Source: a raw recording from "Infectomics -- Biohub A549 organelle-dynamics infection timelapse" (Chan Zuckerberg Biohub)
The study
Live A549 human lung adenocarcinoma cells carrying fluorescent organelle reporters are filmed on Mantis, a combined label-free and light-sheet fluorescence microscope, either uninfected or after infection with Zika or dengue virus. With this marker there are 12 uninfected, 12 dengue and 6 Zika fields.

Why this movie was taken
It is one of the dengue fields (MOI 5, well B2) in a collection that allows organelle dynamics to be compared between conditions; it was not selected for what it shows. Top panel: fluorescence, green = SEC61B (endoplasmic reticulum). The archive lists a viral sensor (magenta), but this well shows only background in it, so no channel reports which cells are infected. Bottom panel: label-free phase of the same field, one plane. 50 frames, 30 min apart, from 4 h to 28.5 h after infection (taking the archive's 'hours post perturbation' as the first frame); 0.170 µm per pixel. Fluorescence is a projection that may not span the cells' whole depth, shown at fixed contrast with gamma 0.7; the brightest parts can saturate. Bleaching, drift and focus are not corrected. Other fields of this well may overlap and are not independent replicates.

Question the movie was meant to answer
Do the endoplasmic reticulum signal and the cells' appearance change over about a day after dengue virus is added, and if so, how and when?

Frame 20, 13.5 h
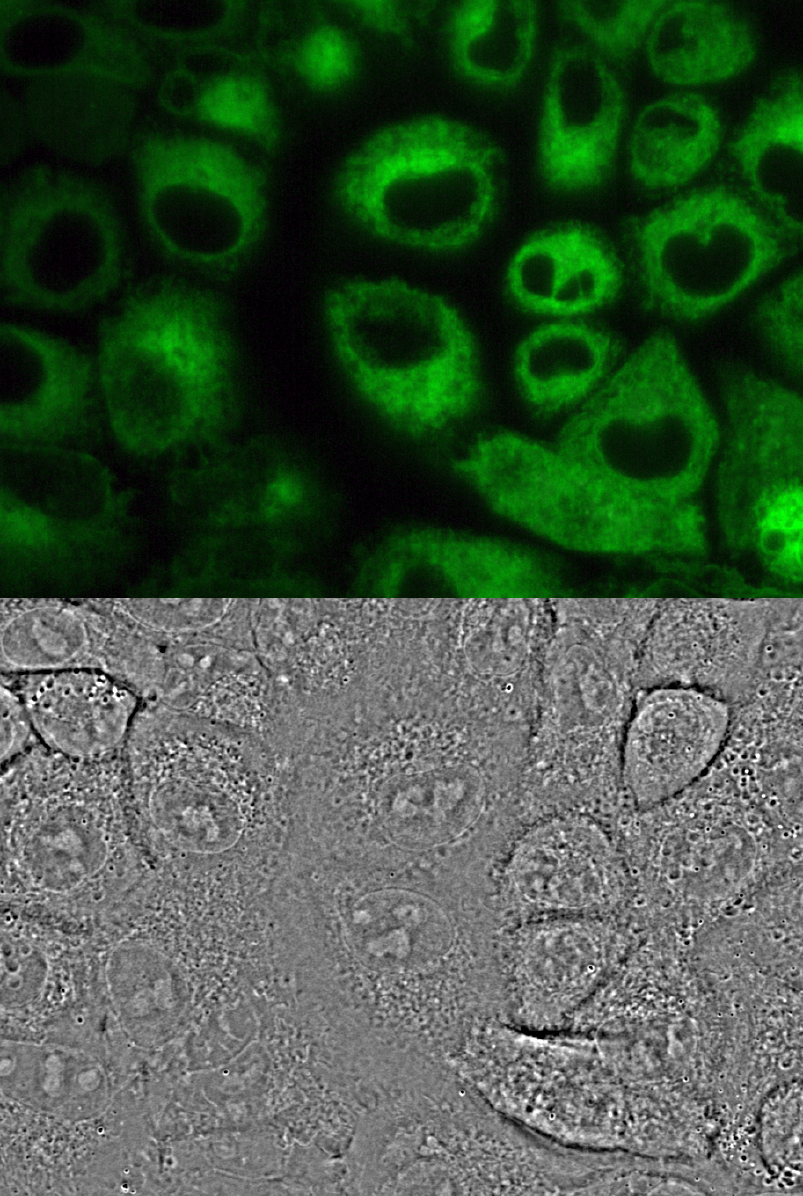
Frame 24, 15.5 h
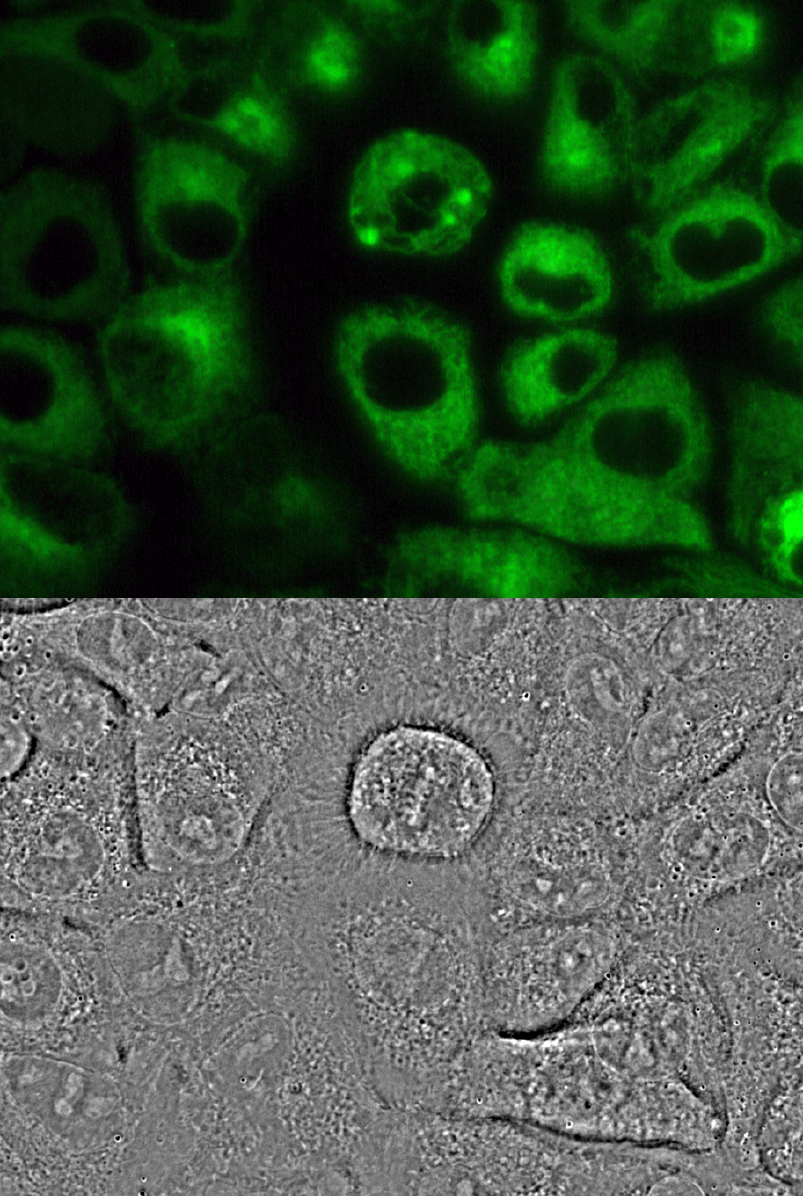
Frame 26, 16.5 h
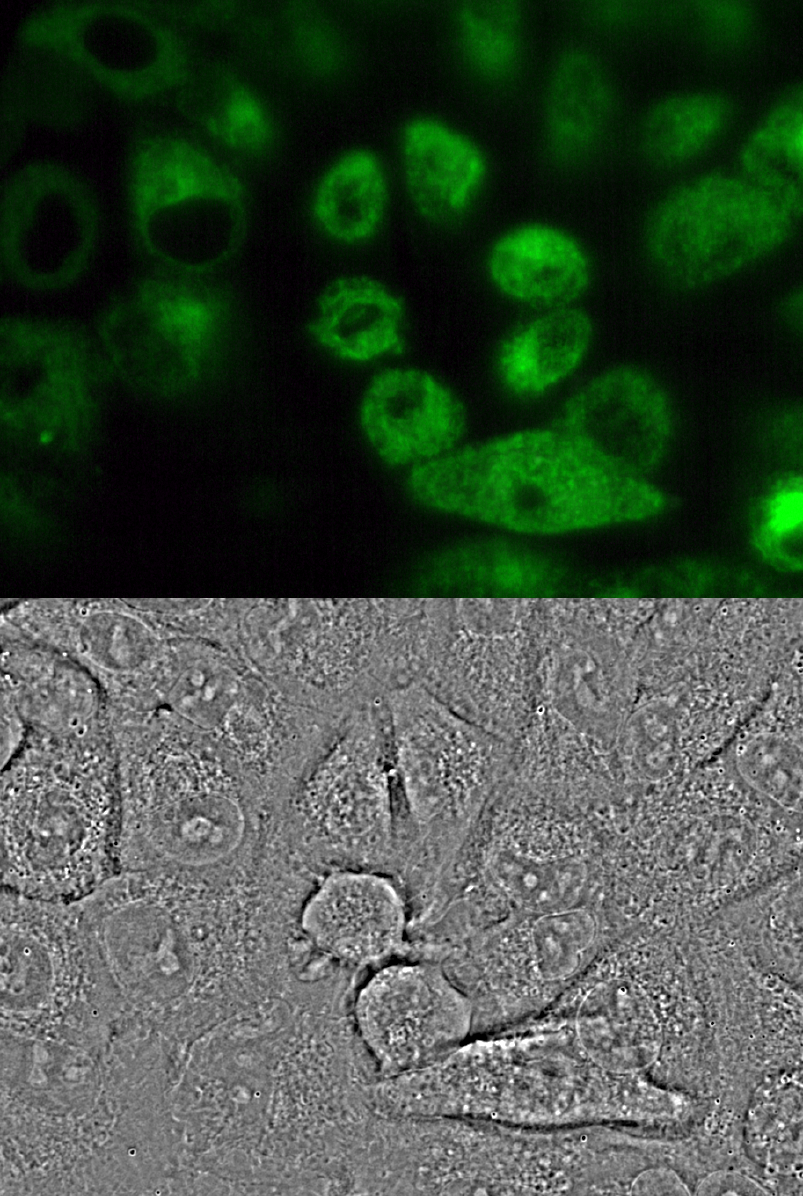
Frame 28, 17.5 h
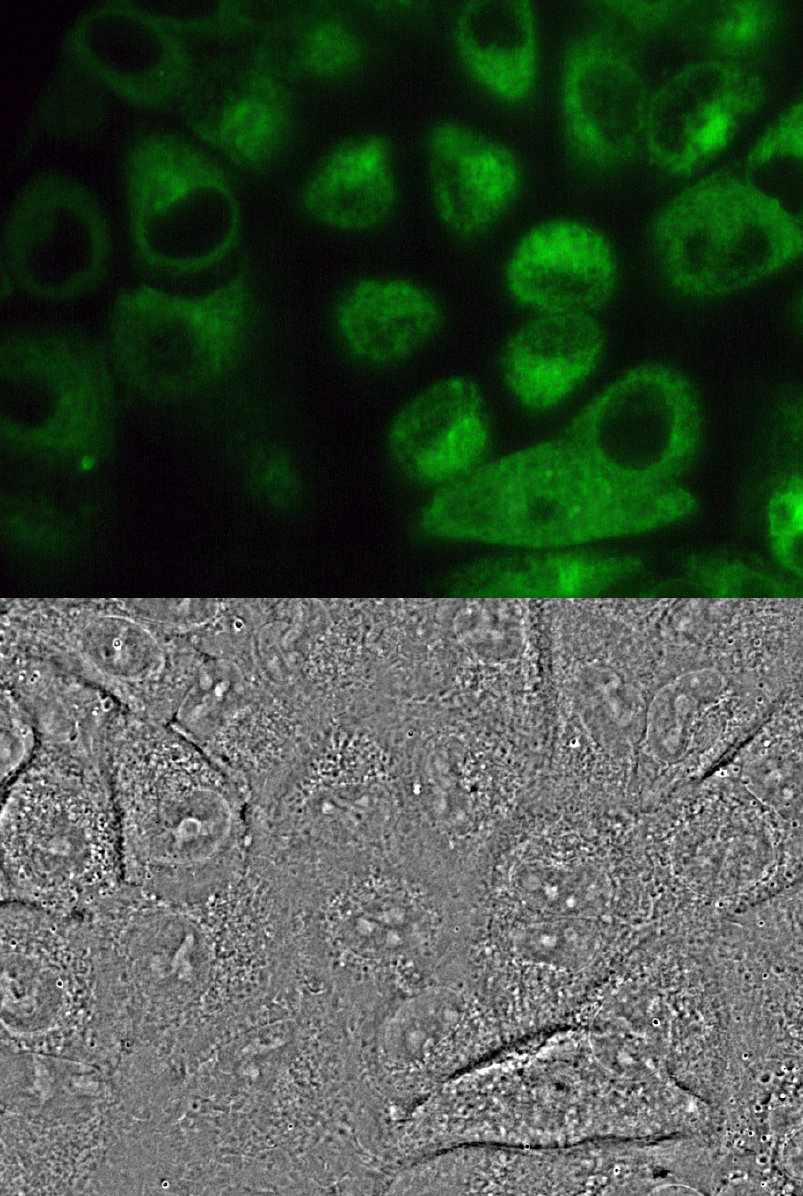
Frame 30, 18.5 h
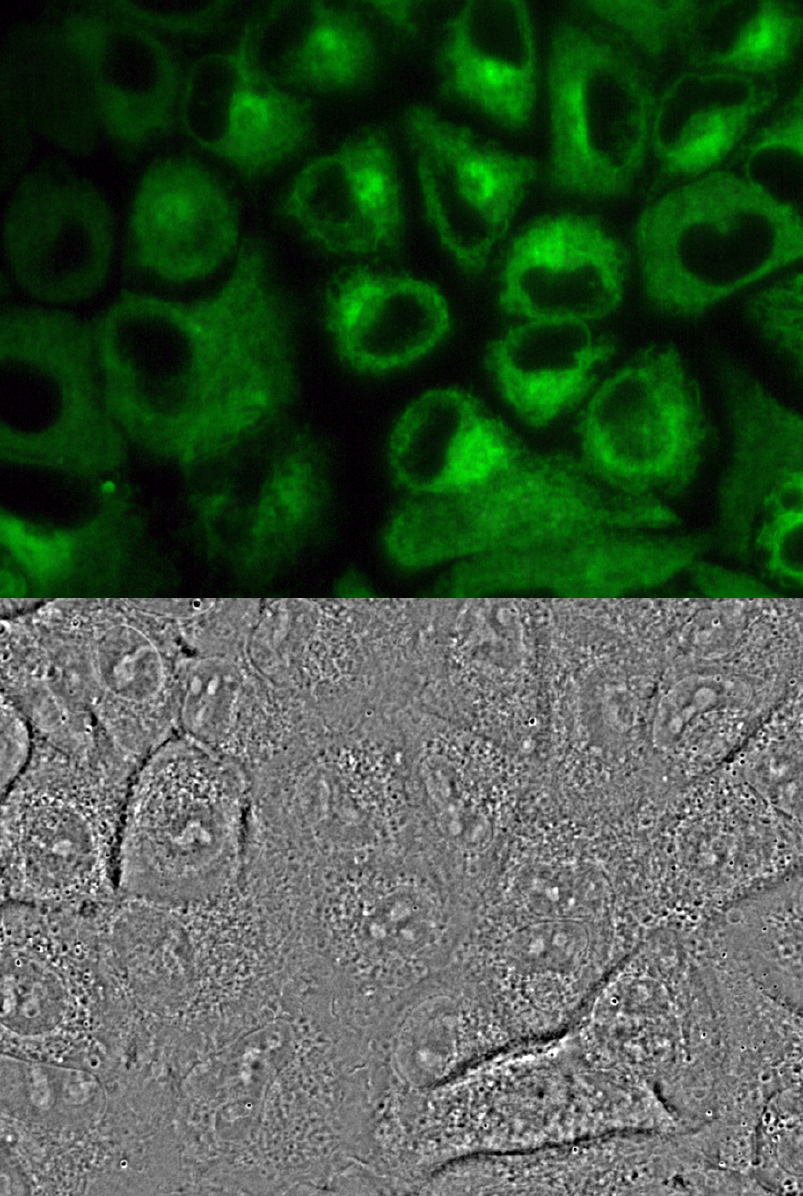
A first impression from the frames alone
Recently divided cells seem spared from the late death cluster. Seen: the daughters of these five divisions (about 13-21 h) appear to stay intact to the end as far as they can be followed. The spindle-shaped cell, the flat left-hand cell, the notched-nucleus cell and the large bottom-edge cell bleb without a division having been seen. Inference: passing mitosis may lower susceptibility by diluting viral or stress products. Alternatively, heavily infected or stressed cells may arrest first and die later, so division marks health rather than conferring protection. The upper-right neighbour and the left-edge cell that die later could be earlier daughters, so the rule is not established. ER layout and division history are confounded, because daughters tend to be compact.

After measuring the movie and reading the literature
Some recently divided cells also died late
In lung cells filmed for a day after dengue virus was added, all 10 daughters of five noted divisions seemed to last to the end, but a daughter of a division overlooked in the same film, and one in a second film, burst into blebs, so having divided did not reliably spare a cell.

What could not be tested comes first: no channel reports infection, lineages were completed by eye for only part of one field, and no hazard analysis was run. The data can show whether a divided cell ever dies in the late wave, not whether division alters its risk.

Between 22 and 28.5 h cells here die by sudden, violent blebbing. Strongly textured phase area rises from about 0.6-2.3% before frame 37 to 12.9% at frame 42; three other dengue movies also rise and two controls do not.

The reader saw that daughters of five divisions stayed intact while several cells not seen to divide died. That holds: 10 of 10 daughters last to the end as far as I could follow them. The left-hand corpse at frame 39 is the flat neighbour, not the domed daughter above it.

The rule does not hold. Two divisions in the field were not counted, at frames 12-13 and 19-20. In the second, a metaphase plate at 13.0 h gives two daughters by 13.5 h. The lower daughter can be followed in phase and ER signal to frame 41 and is a blebbing corpse at 24.5 h. This is the outcome the reader named as refuting.

A second field of the well gives another case. In field_B_2_000001 a cell divides by 7.0 h; its daughters stay paired for 17 h, then one blebs at 24.0 h and its sister lives. In all, 2 of 16 followed daughters die.

Some measurements go the other way. In the main field about 1 of 14 known daughters but about 6 of 14 other cells die after 22 h (p = 0.077; rough tally, dependent cells), and two other movies contain examples that fit the reader. A partial association therefore remains possible. It could mean that healthier or less infected cells keep dividing, that daughters die after filming ends, or that deaths cluster in space: the dead daughter touches a cell that died an hour earlier.

Could the projection have made the key case? The fluorescence projection can merge touching cells, and does so partly at frame 41. The phase image is a single plane and shows two separate corpses from frame 42 to 50 where one stood at 40-41. Half-hour sampling leaves identity to position and neighbours, the chief remaining weakness.

No paper accompanies the record. Death of daughters after division is already filmed in Zika-infected neural progenitors (PMC5180086), and four searches found no test of division history in dengue. Conclusion: the observation is right for the five divisions chosen, the rule is contradicted, and nothing new is established.

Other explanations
1. Health or infection marker: heavily infected or stressed cells stop dividing and die later. Fits the nominal excess of deaths in undivided cells; no infection readout, untested. About 45%.
2. Protection by mitosis (dilution of viral or stress products): the absolute form is contradicted by two daughter corpses; a partial effect is neither excluded nor tested. About 10%.
3. Delay: surviving daughters are followed only about 7.5 to 18.5 h after birth; the two that died did so at about 11 and 17 h. Later deaths would be missed. About 35%.
4. Spatial clustering: the notched-nucleus cell and the dead daughter touch and die 1 h apart, so position or local spread may matter more. Untested, about 30%.
5. No difference at all, small-number chance: about 35%; the tally leans against it without deciding.
6. Imaging stress alone as cause of the wave: two control fields filmed the same way lack it; about 5%.
Percentages are not exclusive.

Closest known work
PMC5180086 (opened, passages only): live imaging of Zika-infected neural progenitors, divisions followed individually; abnormal mitoses more frequent than in mock, and death of progeny, including a bipolar division followed by death in interphase (Fig. 6D caption suggests the closest picture). Same: flavivirus, live lineage, daughters that die. Different: Zika, neural progenitors, 24-72 h, chromosome marker; in the passages read, no comparison of divided with undivided cells. What is left as new here: nothing established; only two individual daughter deaths in dengue-exposed A549.
PMC5618009 (not opened; abstract): review of apoptosis in flavivirus infection, dengue included; the death wave in general.
PMC4823927 (not opened; abstract): dengue-induced autophagy and ER stress protect cells; a different protection.
PMC10359942 (not opened): mother-cell history sets daughter fate under glucose loss, without infection.
Four searches, matching titles and abstracts, found no test of division history against death in dengue infection; that is a limited search.

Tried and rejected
Automatic corpse measure by local phase contrast separates dengue from control movies but not cell by cell. Edge matching between B2 fields gave 0.09-0.19, but the same strip one frame later scored only 0.20, so the test cannot prove that fields do not overlap. Tracing the left-edge corpses in the main field and the frame-46 corpse in field_B_2_000001 to a division was not resolved. A last sheet of the lower right was not shown. Not done: full hazard analysis, blind counting, all 12 dengue fields, Zika.

